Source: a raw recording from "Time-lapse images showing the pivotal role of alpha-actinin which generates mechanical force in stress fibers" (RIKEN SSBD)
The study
The authors compare mouse C2C12 myoblasts expressing an shRNA against all four isoforms of the actin crosslinker alpha-actinin (a knockdown, not a knockout) with cells expressing a non-targeting shRNA. The dataset holds confocal time-lapse of stress fibers, FRAP of GFP-actin, and 4-hour phase-contrast movies of sparse cells on glass or 2.3 kPa polyacrylamide gel.

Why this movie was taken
It is one of several control recordings in a single-cell migration assay, collected for comparison with knockdown cells and between substrates. Cells express the non-targeting shRNA and were seeded sparsely on fibronectin-coated glass and grown overnight. Single panel; grey is phase contrast (Nikon BioStation IM, 37 C, 5% CO2), with no fluorescent marker. 25 frames, 10 min apart, 0 to 240 min; 0.441 µm per pixel, field 353 x 265 µm. No stimulus or drug is recorded. Seven focal planes 2 µm apart were taken; only the sharpest overall is shown, so features at other heights may blur. Contrast is fixed, bright halos can clip, and drift and background are uncorrected. Whole-field brightness changes are probably instrumental; stationary blurred rings or shading are probably out-of-focus material or optics. This recording was not chosen for its content and may be uneventful.

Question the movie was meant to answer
How, if at all, do control cells on glass change position and shape over four hours?

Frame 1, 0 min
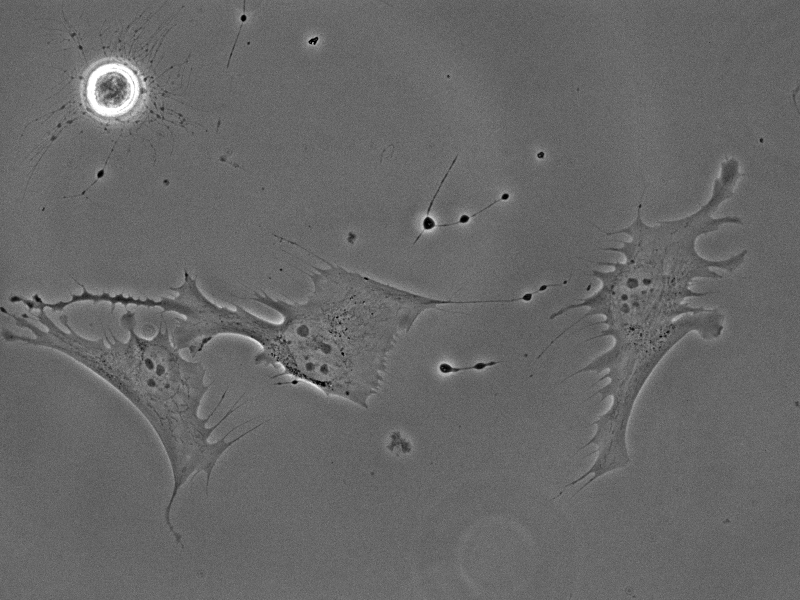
These C2C12 myoblasts, mononucleate muscle precursors, crawl by pushing out actin-rich protrusions, gripping fibronectin through integrin adhesions, and pulling on them with actomyosin stress fibers until the rear lets go. Alpha-actinin crosslinks actin in those fibers. These cells carry the non-targeting shRNA and should retain it, so the recording sets the control baseline for movement and shape on stiff glass.

Three cells are well spread and flat, with dark nucleoli in their nuclei and granules, probably vesicles, clustered nearby. Their edges bow inward between pointed attachment sites, the shape expected when a contractile cortex is held at discrete adhesions. The two neighbors on one side lie close enough to touch, while the third stands alone with broad-tipped protrusions that may be advancing; one frame cannot give direction. Thin, beaded strands trailing from cells or stranded on the glass are probably retraction fibers and membrane remnants from earlier movement.

The fourth cell has rounded into a ball about 25 µm across, strongly refractile because it is thick. Retraction fibers radiating on all sides show that it was recently spread and drew in its margin while staying tethered. This suggests mitotic rounding, but no chromosomes are resolved, so detachment or early death remains possible.

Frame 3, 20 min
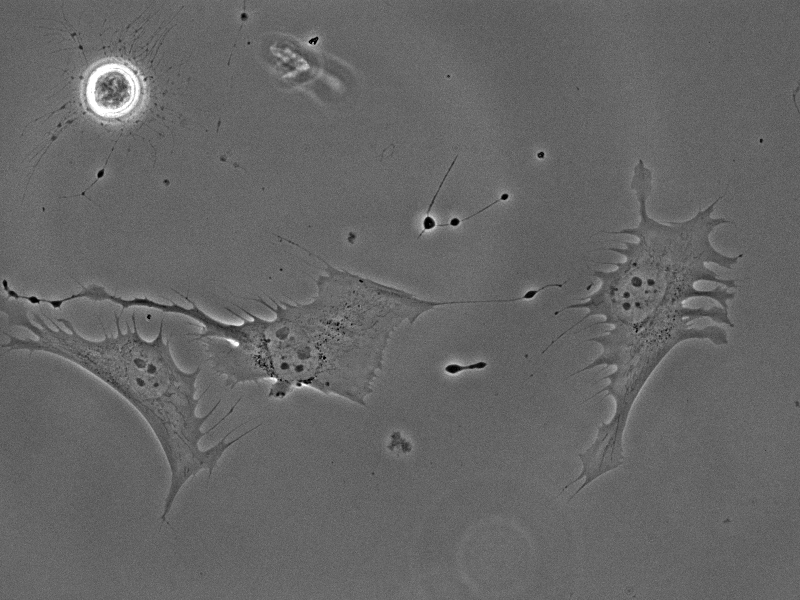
The spread cells are testing the glass with short-lived protrusions, so their shapes change faster than their positions. The solitary cell has withdrawn the long, broad-tipped protrusion I thought might be advancing, mostly by 10 min. By 20 min it has extended another about 20 µm from a nearby slender spike, while its nucleus has moved only slightly. Probably adhesions under the first arm failed against actomyosin pull, while Rac- and Arp2/3-driven actin assembly built the second.

In the touching pair, a thin lamella, apparently from the middle cell, fills the concave gap facing its neighbor. That cell's nucleus shifts about 9 µm the same way, so here protrusion may be coupled to movement of the cell body. Its long process thins, suggesting tension or loss of cytoplasm, and the neighbor's tail shortens.

The rounded cell stays round, without elongation or a furrow. This still fits early mitosis but does not confirm it; death or detachment remains possible.

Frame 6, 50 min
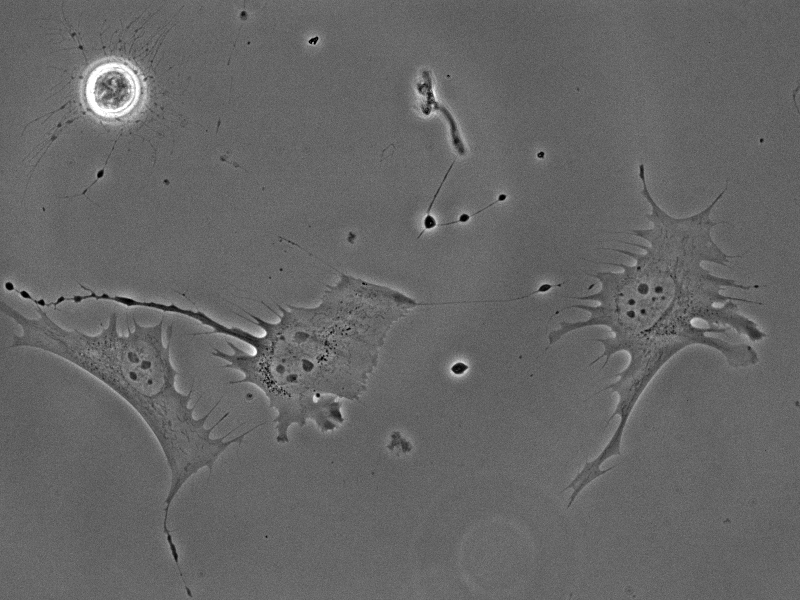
The spread cells extend protrusions on several sides, but few hold long enough to draw the cell along. The middle cell loses the lamella it had pushed toward its neighbor, leaving spikes, and its nucleus stops advancing, shifting only about 3 µm, mostly toward the lower flank; that protrusion therefore gave no lasting travel. Its long process becomes more beaded as it thins. On its lower flank a broad lobe spreads by 30 min, shrinks by 40, and ends ragged and phase-dense, probably ruffling where new adhesions failed to mature.

The neighbor's tail reverses its shortening: a small fan forms at the tip, which advances about 35 µm while the shaft behind narrows to a thread and the nucleus hardly moves. The solitary cell's upper arm collapses to a spike as lobes grow on both flanks.

The rounded cell still shows no furrow after at least 50 min, so mitotic arrest or death gains weight, though slow mitosis remains possible. The fragment now in focus is probably a drifting cell remnant.

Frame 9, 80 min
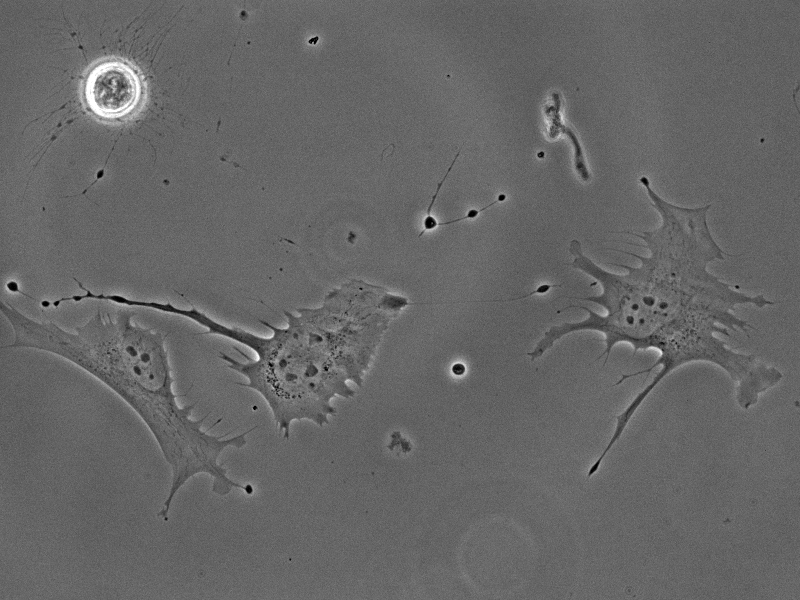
The spread cells keep replacing protrusions, but now tails shorten too, as if contraction is overcoming the weaker adhesions. The neighbor's thread-like tail gives way by 60 min and pulls back about 35 µm, cancelling its earlier advance; a piece left beyond the tip lies closer by 70 min, so it was probably still tethered. A lobe beside the tail spreads by 70 min and partly retracts to a dense knob by 80.

The solitary cell's lower tail narrows and retracts about 18 µm, while its flank arms extend, thin and regrow within 10-20 min, and a broad fan opens on one side by 80 min. Its nucleus shifts only about 5 µm, so no leading edge clearly dominates yet. The middle cell's free edge turns phase-dense, probably ruffling, and draws in slightly.

The rounded cell has no furrow after at least 80 min, which makes normal mitosis less likely, though its tethers hold and it shows no obvious blebbing. It is not static: the brightest part of its halo has shrunk steadily, by about 40% since the start, as its granular interior widens. It is probably slowly flattening or losing dense contents.

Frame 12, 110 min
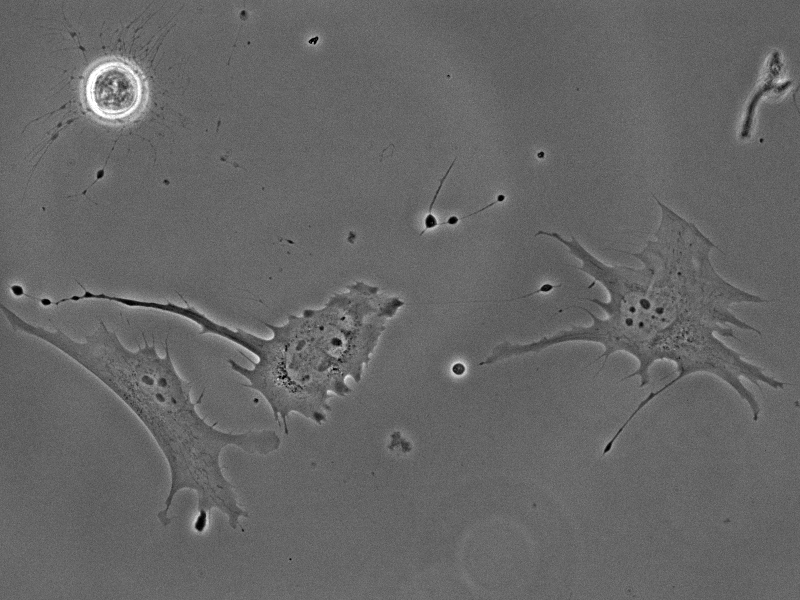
The neighbor is now moving its body, not only its edges. It spreads a broad, thin fan between its two lower tips by 90 min, and its nucleus follows about 15 µm toward that end as the opposite end narrows. Protrusion, adhesion and actomyosin pull are probably coupled along one axis here. The front is not settled: the fan turns ragged by 100 min and leaves phase-dense material by 110, while a side lobe extends to within a few µm of the middle cell's spikes.

The solitary cell barely moves its nucleus despite larger protrusions. One flank arm advances about 27 µm by 100 min and retreats slightly; the opposite arm lengthens, then retracts about 16 µm, and the fan seen at 80 min breaks into spikes. Competing arms probably cancel one another's pull. The middle cell's nucleus shifts several µm away from its long process, and phase-dense patches along its serrated free edge at 100 min, probably ruffles, largely fade.

The rounded cell is still tethered and undivided after at least 110 min, and its halo keeps weakening, so prolonged arrest or injury looks more likely than normal mitosis.

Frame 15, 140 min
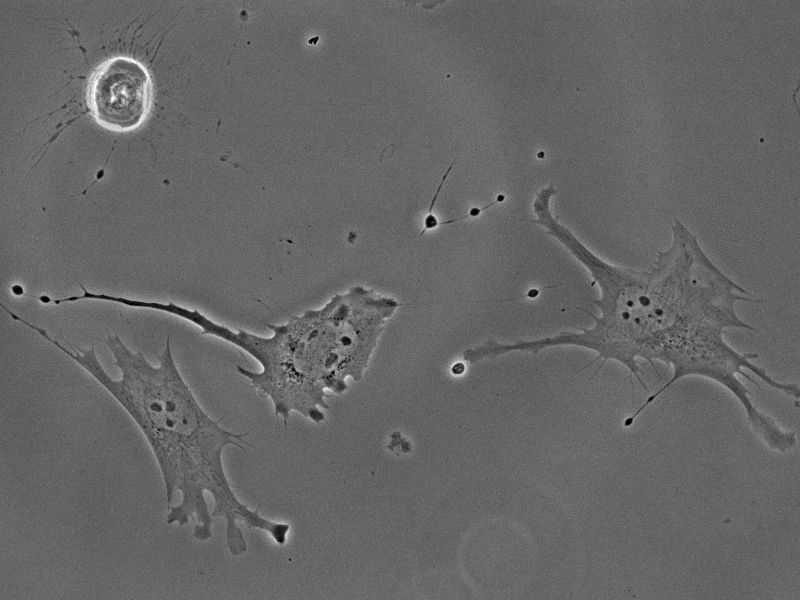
The rounded cell changes state after more than two hours of gradual weakening of its halo. It is still a compact ball at 130 min, its bright rim about 29 µm across, but by 140 min the rim is an oval about 33 by 29 µm, thinner and dimmer, with a pale gap between it and the granular interior. The cell has probably either flattened or swollen. Its tethers persist and no furrow is visible. Late anaphase elongation would reopen the case for slow mitosis, but mitotic exit without division, respreading, or swelling before death would fit too.

The neighbor keeps crawling. Its nucleus advances another 11 µm or so as its rear draws down to a thread, so its polarity is holding longer than before. The side lobe that approached the middle cell withdraws to spikes by 130 min. Its front splits into fingers, one ending in a dense tip. The phase-dense material at its lower end is gone by 120 min, either resorbed or detached.

The solitary cell lengthens two opposed arms by about 20 µm each while its lower tail shortens by 15 µm. Its nucleus moves only about 2 µm, which supports competing pulls. The middle cell stays nearly in place.

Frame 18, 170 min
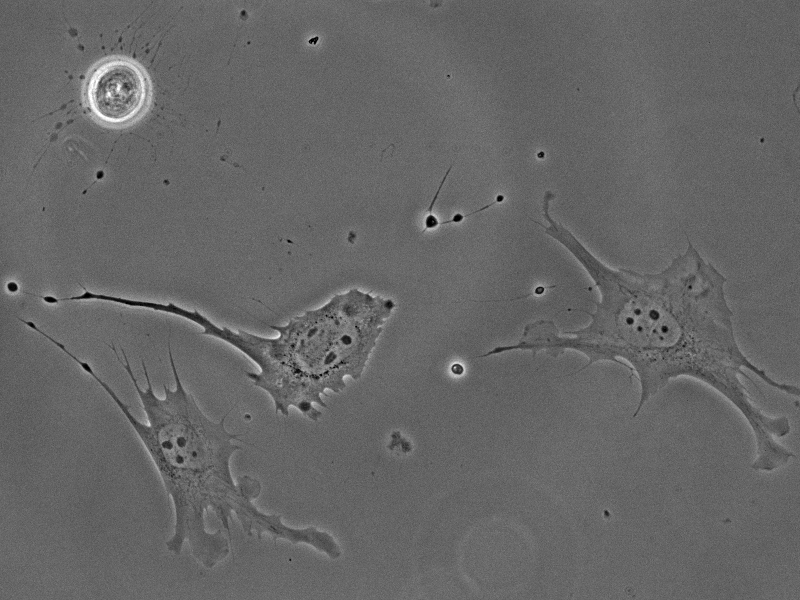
The rounded cell does not follow its change of shape with division or respreading: the oval persists at 150 min, then becomes a ball again by 170 with a broad, even halo, much dimmer at its peak than at the start, and still no furrow. That makes late anaphase elongation at 140 min unlikely. Its tethers now look like rows of separate, swollen beads, so they are probably breaking up. Nearby debris stays equally sharp, so defocus does not easily explain the beads. Injury with swelling is gaining weight, though prolonged arrest remains possible.

The neighbor migrates most persistently. Its nucleus advances another 16 µm or so; the dense front tip disappears as a fan spreads by 160 min, then extends into an arm about 25 µm beyond it. The rear thread pulls into view and beads, while spikes mark the retreating margin, as expected if rear adhesions are yielding to contraction.

The solitary cell withdraws and regrows its upper arm, while a side arm collapses to a spike by 170 min with a new lobe at its base. Its nucleus moves only about 5 µm. The middle cell stays put.

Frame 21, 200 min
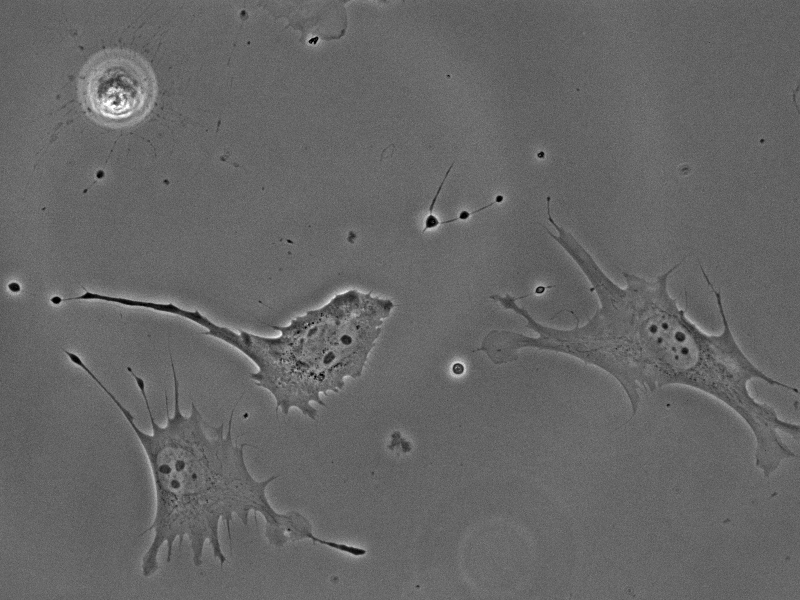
The neighbor keeps its polarity by freeing its rear while its front reorganizes. Its rear thread recoils about 26 µm and thickens into a bulb at the tip, and its nucleus advances another 10 µm or so. The front arm collapses to a beaded stalk by 180 min, regrows a small fan, then ends as a dense spike, while the margin around it broadens into many fingers. Probably many small adhesions now share the traction.

The solitary cell finally shifts its body: its nucleus moves about 11 µm, mostly after 190 min, toward its lower arms. The flank lamella withdraws to spikes, although the opposite arm forks and refans, so the tug-of-war is only partly resolved. The middle cell ruffles but stays put. Another cell's thin lamella enters from outside the field by 180 min.

The rounded cell's halo splits into wider rings and its contents turn lopsided, without a furrow; it may be lifting off. Its swollen tether beads fade while nearby debris stays sharp, so injury or death now looks likeliest, though local defocus may contribute.

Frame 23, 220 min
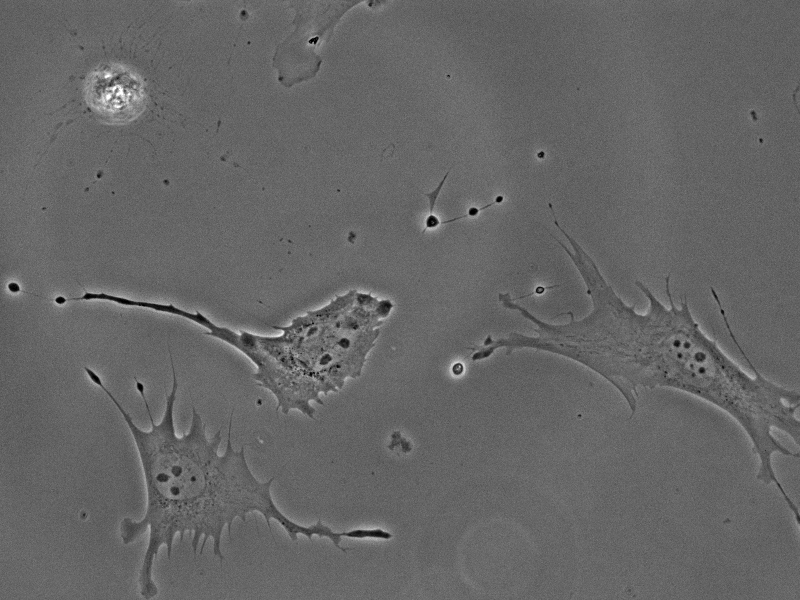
The rounded cell fails abruptly: by 210 min its wide halo has collapsed, its overall width has fallen from about 36 to 28 µm, and its contents look coarse and mottled, without a furrow. The dense bead on one of its tethers fades over the same period while nearby debris stays sharp. Its membrane has probably ruptured and released dense contents, as in necrotic forms of death [PMC5752838], although nothing here reports permeability. It remains among its tethers, which weakens my suggestion of lifting off.

The solitary cell now moves its body consistently, as the tug-of-war tips toward one end. Its nucleus advances about 12 µm toward the lower arms, about 7 µm and then 5 µm per 10 min. A lower arm lengthens by about 15 µm by 210 min, then narrows to a thread that leaves the field. The opposite fan collapses into dense, probably ruffling tips, so that side is probably losing traction.

The neighbor slows: its nucleus moves only about 3 µm, although its rear thread recoils another 12 µm. The dense side spike spreads into a fan by 210 min, then condenses about 14 µm away, so such spikes may be arms pausing between protrusions, while a separate lower arm lengthens. The middle cell stays put, and the incoming cell's lamella advances about 20 µm. A stranded, thread-like remnant between the middle and solitary cells opens a small flat sheet from 210 min, perhaps by local actin assembly.

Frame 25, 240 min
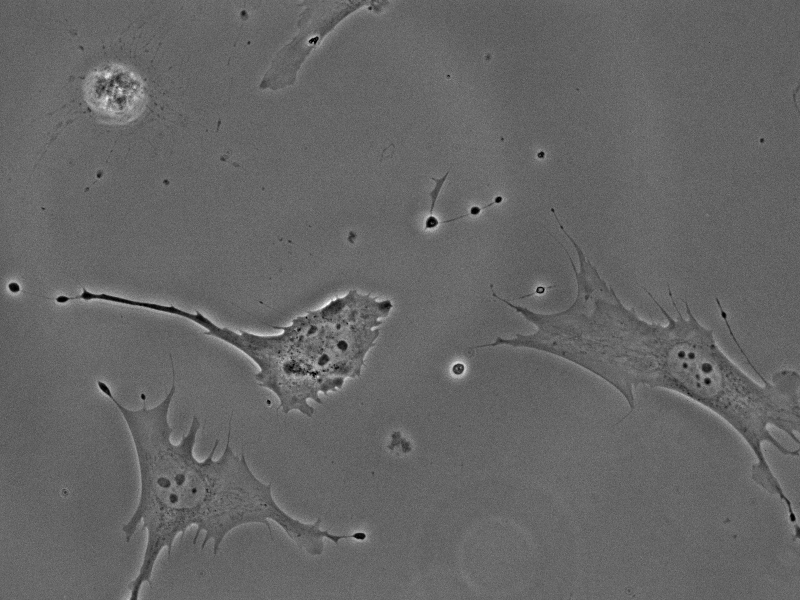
The spread cells end the recording still remodeling their edges faster than they move. The solitary cell keeps edging toward its lower arms, its nucleus moving another 5 µm or so, about half the previous rate. At the opposite end, one dense tip thins to a spike by 230 min while the other refans, then collapses by 240, so protrusion there is not yielding lasting traction. The lower thread ends in a dense bead that draws back slightly, with a lobe spreading behind it.

The neighbor's nucleus creeps about 4 µm as its rear bulb recoils 7 µm. Its side spike retracts about 12 µm while a small fan opens behind the tip, so the spike was not merely pausing. Its lower arm has meanwhile reached the edge of the field by 230 min and runs out of view by 240, so the cell now pulls along at least two front arms. The incoming lamella narrows as it advances.

The middle cell stays put, with granules clustering beside its nucleus. The rounded cell, already without its strong halo, loses its bright center and remains among its tethers, undivided after four hours, so death is the likeliest reading, though phase contrast alone cannot prove it. The stranded remnant's flat sheet enlarges and sends out a fine spike. Among these controls, only the neighbor showed sustained migration; the solitary cell moved appreciably only late.

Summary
Myoblasts crawl by extending actin-rich protrusions, gripping fibronectin and contracting against those grips; the body moves only when one side's hold outlasts the other's. Here the three spread cells remodeled their edges from the first frames, but most arms lasted only tens of minutes. From 0 to 80 min the bodies shifted little. The neighbor then polarized: its nucleus followed a spreading front from about 90 min while its rear thinned to a thread that recoiled by 200 min, and it slowed after that. The solitary cell's opposed arms apparently canceled until about 160 min. It then elongated, and its nucleus advanced toward the lower arms, fastest at 190-220 min. The middle cell kept its long process and stayed near its starting place while its body became smaller and more phase-dense. The rounded cell never showed a furrow: its halo weakened from the first frames, it turned oval at 140 min, was round again by 170, and lost its halo abruptly by 210, probably by rupturing as it died.

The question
Control cells on glass reshape continually but travel unevenly. Comparing 0 and 240 min, the neighbor's nucleus ended about 50 µm from its start, the solitary cell's about 41 µm away, and the middle cell's only 5-10 µm away. The neighbor's travel falls mostly between 80 and 200 min, at roughly 4-5 µm per 10 min, the solitary cell's mostly between 140 and 240. The neighbor changed from a tailed triangle to a many-armed shape, the solitary cell became elongated, and the middle cell contracted. Stationary debris holds its place to within about 0.5 µm, so these are real movements, not drift. This movie answers partly: movement is clear for these three cells, but so few cannot define a control average or show alpha-actinin's role. Cells in three other control recordings, judged by eye, ranged from about 10 to over 100 µm of travel.

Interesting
1. The neighbor touches the middle cell early, then migrates away and leaves a wide gap by 140 min. Its side lobe came within a few µm of the middle cell at 110 min and had withdrawn to spikes by 130. This could be contact inhibition of locomotion, which in neural crest cells involves N-cadherin contacts and loss of nearby matrix adhesions [PMC5988567]; confidence is low from one pair, and other lobes withdrew without meeting a cell. Compare the directions of many colliding and isolated cells, and block N-cadherin.

2. A stranded remnant between the middle and solitary cells stays thread-like to 200 min, then opens a small flat sheet at 210 that enlarges and sends out a spike by 240. A bead on its branch meanwhile wanders back and forth over about 12 µm of the strand. A nucleus-free fragment may retain working actin; bead motion alone could be passive. Confidence is moderate for active spreading and low for its cause. Label actin, membrane and DNA, then inhibit Arp2/3 or myosin.

3. The rounded cell stays undivided among its tethers for four hours. Beads on a tether swell until about 170 min, then fade as the cell loses its halo, while nearby debris stays sharp. This could be prolonged mitotic arrest followed by death, or injury without mitosis, since detaching interphase cells also round up and leave retraction fibers [PMC10165398]. I am fairly confident that it did not divide and probably lysed, but not of the cause. Test with a histone reporter, propidium iodide and a caspase sensor.

